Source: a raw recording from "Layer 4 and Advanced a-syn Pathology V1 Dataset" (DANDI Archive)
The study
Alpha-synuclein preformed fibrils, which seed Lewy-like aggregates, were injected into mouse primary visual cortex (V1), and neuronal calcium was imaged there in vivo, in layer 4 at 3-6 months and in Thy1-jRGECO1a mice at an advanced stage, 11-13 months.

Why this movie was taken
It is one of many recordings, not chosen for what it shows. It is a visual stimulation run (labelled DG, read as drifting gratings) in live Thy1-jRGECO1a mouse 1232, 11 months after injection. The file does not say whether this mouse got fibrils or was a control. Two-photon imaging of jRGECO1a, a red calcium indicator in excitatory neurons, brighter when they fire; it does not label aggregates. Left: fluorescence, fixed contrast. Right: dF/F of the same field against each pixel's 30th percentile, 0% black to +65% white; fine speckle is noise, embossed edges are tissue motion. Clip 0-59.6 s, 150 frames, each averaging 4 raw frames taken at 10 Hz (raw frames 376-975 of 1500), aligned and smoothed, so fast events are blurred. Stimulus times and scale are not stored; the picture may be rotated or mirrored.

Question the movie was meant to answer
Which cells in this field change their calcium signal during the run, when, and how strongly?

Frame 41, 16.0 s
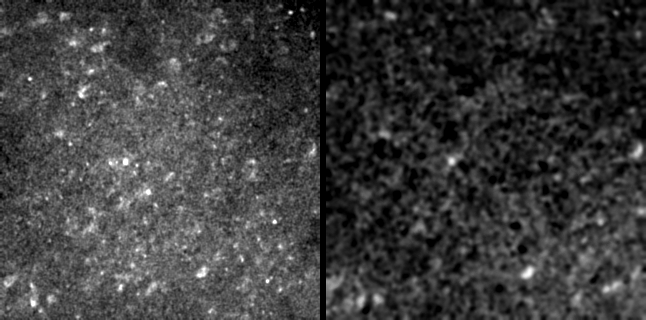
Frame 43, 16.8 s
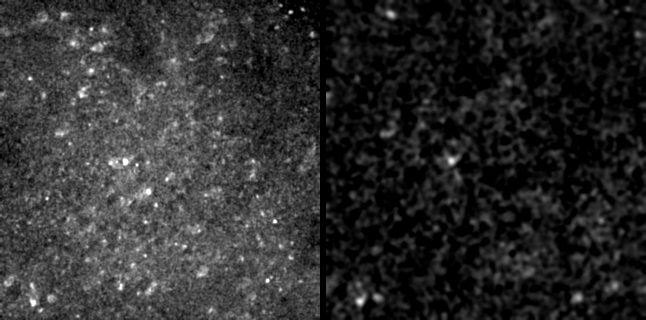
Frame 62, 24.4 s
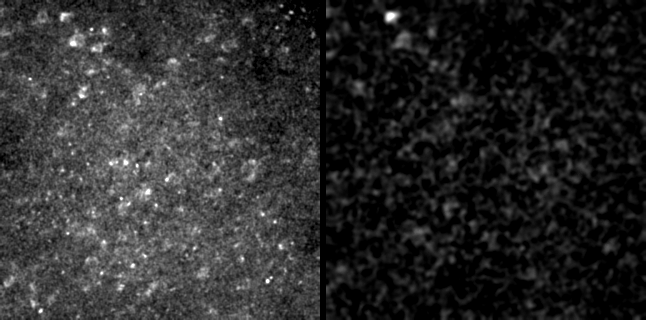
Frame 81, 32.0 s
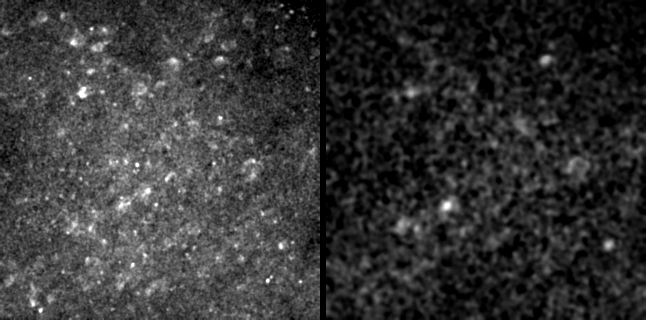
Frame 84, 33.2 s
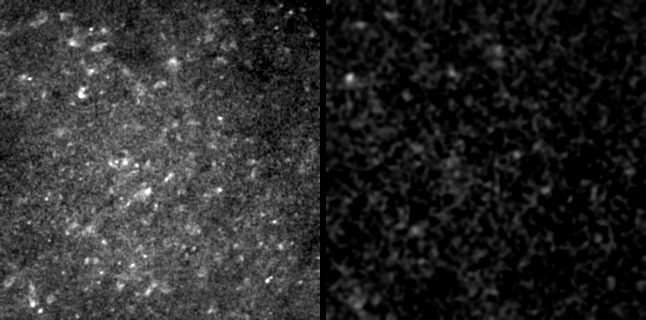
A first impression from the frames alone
The three clearest depth displacements come about 20 s apart, each followed about 1 s later by a field-wide dip. Loss of puncta peaks near 16.4, 36.0-36.4 and 56.4 s. The onsets recorded in the notes are near 15.6, 35.2 and 56.0 s, so the spacing is 19.6-20.4 s. After each, the tissue signal drops broadly (17.2-18.0, 37.6 and 57.6 s). The notes treat the shifts as incidental animal movement. A spacing near 20 s equals about five of the suspected 4-s cycles, so the movement may be locked to the protocol: a recurring stimulus that startles the mouse or makes it run, a block boundary, or an instrument event. The dip could be suppression after movement, loss of shared drive, or refocusing. There are only three events of very unequal size, and a smaller shift near 21.4 s does not fit, so chance is possible.

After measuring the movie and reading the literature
Brain shifts 20 s apart are probably coincidence
Three times in one minute the imaged tissue moved in depth, about 20 seconds apart, but another recording of the same mouse has similar shifts 28 and 30 seconds apart, so a fixed 20-second trigger is unlikely, though without stimulus or movement records it cannot be excluded.

What is missing comes first: no stimulus, running or pupil record is available, and 900 of 1500 raw frames are outside the clip. The cause of the movement is therefore untested.

The events themselves are real. At 16.4, 36.0 and 56.4 s the image loses its likeness to the rest of the clip, from about 0.85 to 0.80, 0.48 and 0.76. Sideways realignment does not help. These three and a smaller event at 21.6 s change the picture in the same way (all six pairs r 0.19-0.31; at most 0.073 in 190 quiet pairs), and at 36 s other cells come into view. The tissue moved in depth and returned within 1-3 s, as is described for running mice.

The even spacing is probably chance, at about 70%. The same mouse's other run of that age has comparable shifts 28 and 30 s apart, with a lesser one between. None of five other movies supports a 20-s schedule. A planted schedule was found in 63% of trials in that companion run and 88-100% in the other four, so this negative is useful but not complete. Against me, the main clip passes the same test (p 0.015; about 0.09 after allowing for six movies). Equal spacing this close arises in about 4% of random triplets, but the triplet was chosen after viewing and leaves out the 21.6 s event.

The suspected 4-s cycle is supported: whole-field brightness repeats every 3.96-4.05 s in four of six movies, from two mice, weakly in a fifth and not in the sixth. It is probably the stimulus, since V1 neuropil follows gratings reliably, but that is inference. Seven shift onsets show no preferred point in this cycle (p 0.56; the main three alone p 0.20). A lock is not shown, and seven events cannot exclude one.

The following dip is partly there. Two of three are deep (-7.2, -8.4%) and one is not (-2.8%). Together they are deeper than random windows (p 0.04), but the companion run shows none (p 0.96), and troughs of -6.9, -6.3 and -5.7% occur without a shift. Brightness and focus are coupled even outside events in all six movies, so part of the rise and fall may be optical. A rise then fall in V1 at running onset is already published.

Averaging and smoothing blur times but cannot bring new cells into view; the short excerpt could make three irregular events look regular. Practical message: in this clip, signals near 15-17, 21-22, 35-38 and 56-57 s mix depth movement with activity.

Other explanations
1. Movement locked to the stimulus protocol (startle or running, perhaps to particular stimuli), about 20%. For: the spacing is about five ~4-s cycles; whole-field signal shows a cycle of 3.96-4.05 s in 4 of 6 movies (p 0.01, 0.008, <0.002, 0.002), weak in 535 (0.06), absent in 708 (0.13). Focus carries little of that rhythm (2-11% of focus variance against 26-40% of brightness variance in those four). The three main onsets sit fairly close in the cycle (-0.59, -0.79, +0.21 s from the brightness peak), but p = 0.20 with n = 3. Against: all 7 testable onsets in 668 and 669 show no preferred phase (R 0.29, p = 0.56); low power, so not an exclusion.
2. Instrument event (stage, focus drive), about 5%. For: common direction. Against: unequal sizes, graded 1-3 s course, irregular in 669.
3. Other slow physiological movement, about 5%; untested.
For the dip: (a) troughs of ongoing whole-field fluctuation plus return from a bright peak, favoured; (b) focus: frames off the usual plane are brighter even outside events (r between focus match and brightness -0.33 to -0.62 in 6 of 6 movies), so part of the rise and fall may be optical; (c) rise then fall after running onset in V1, known in print, consistent with 2 of 3 events here and not seen in 669.

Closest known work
Nearest: PMC7318612 (passages read): axial shifts of several microns in awake mouse V1 with locomotion change fluorescence and can mimic activity. Same phenomenon; all that is left here is the near-20-s spacing in one clip, which did not repeat. PMC5883328 (passages read): running onset depolarises V1, often followed by hyperpolarisation; resembles the rise then dip, but by voltage imaging with running recorded. PMC5519560 (passages read): V1 neuropil responds reliably to gratings; fits the ~4-s rhythm, with a different cycle length. PMC9905016 (passages read): sounds evoke stereotyped body movements that predict V1 activity; a precedent for rival 1. PMC8643497 (passages read): fibril-seeded mice, S1 hyperactivity; no movement timing in passages read. PMC6181368 (passages read): the jRGECO1a mouse lines, gratings; no such events in passages read.

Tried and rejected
Lateral shift: up to 8 px does not help. Predicted raw frames in run 669: nothing at 940 or 1140, a shift at 1347 near 1340, so 1 of 3; not weighty either way, because the phase of the ~4-s rhythm differs between movies, so runs do not share a clock. Main-run predictions 140, 340, 1140, 1340 lie outside the clip. Phase lock to the ~4-s cycle: not shown (7 onsets, p = 0.56); an eighth event, under way at the start of 669, was left out.
Processing: four-frame averaging and 1-2-1 smoothing blur times by roughly 0.4-0.8 s and could make gaps look more equal, but cannot produce new cells in view. Rigid alignment corrects only in-plane shifts. The 30th-percentile baseline makes displaced cells glow and leaves holes in dF/F, so measurements used the fluorescence panel. Excerpting matters most: 600 of 1500 frames hold at most three events 20 s apart. First and last frames were excluded from event calls.

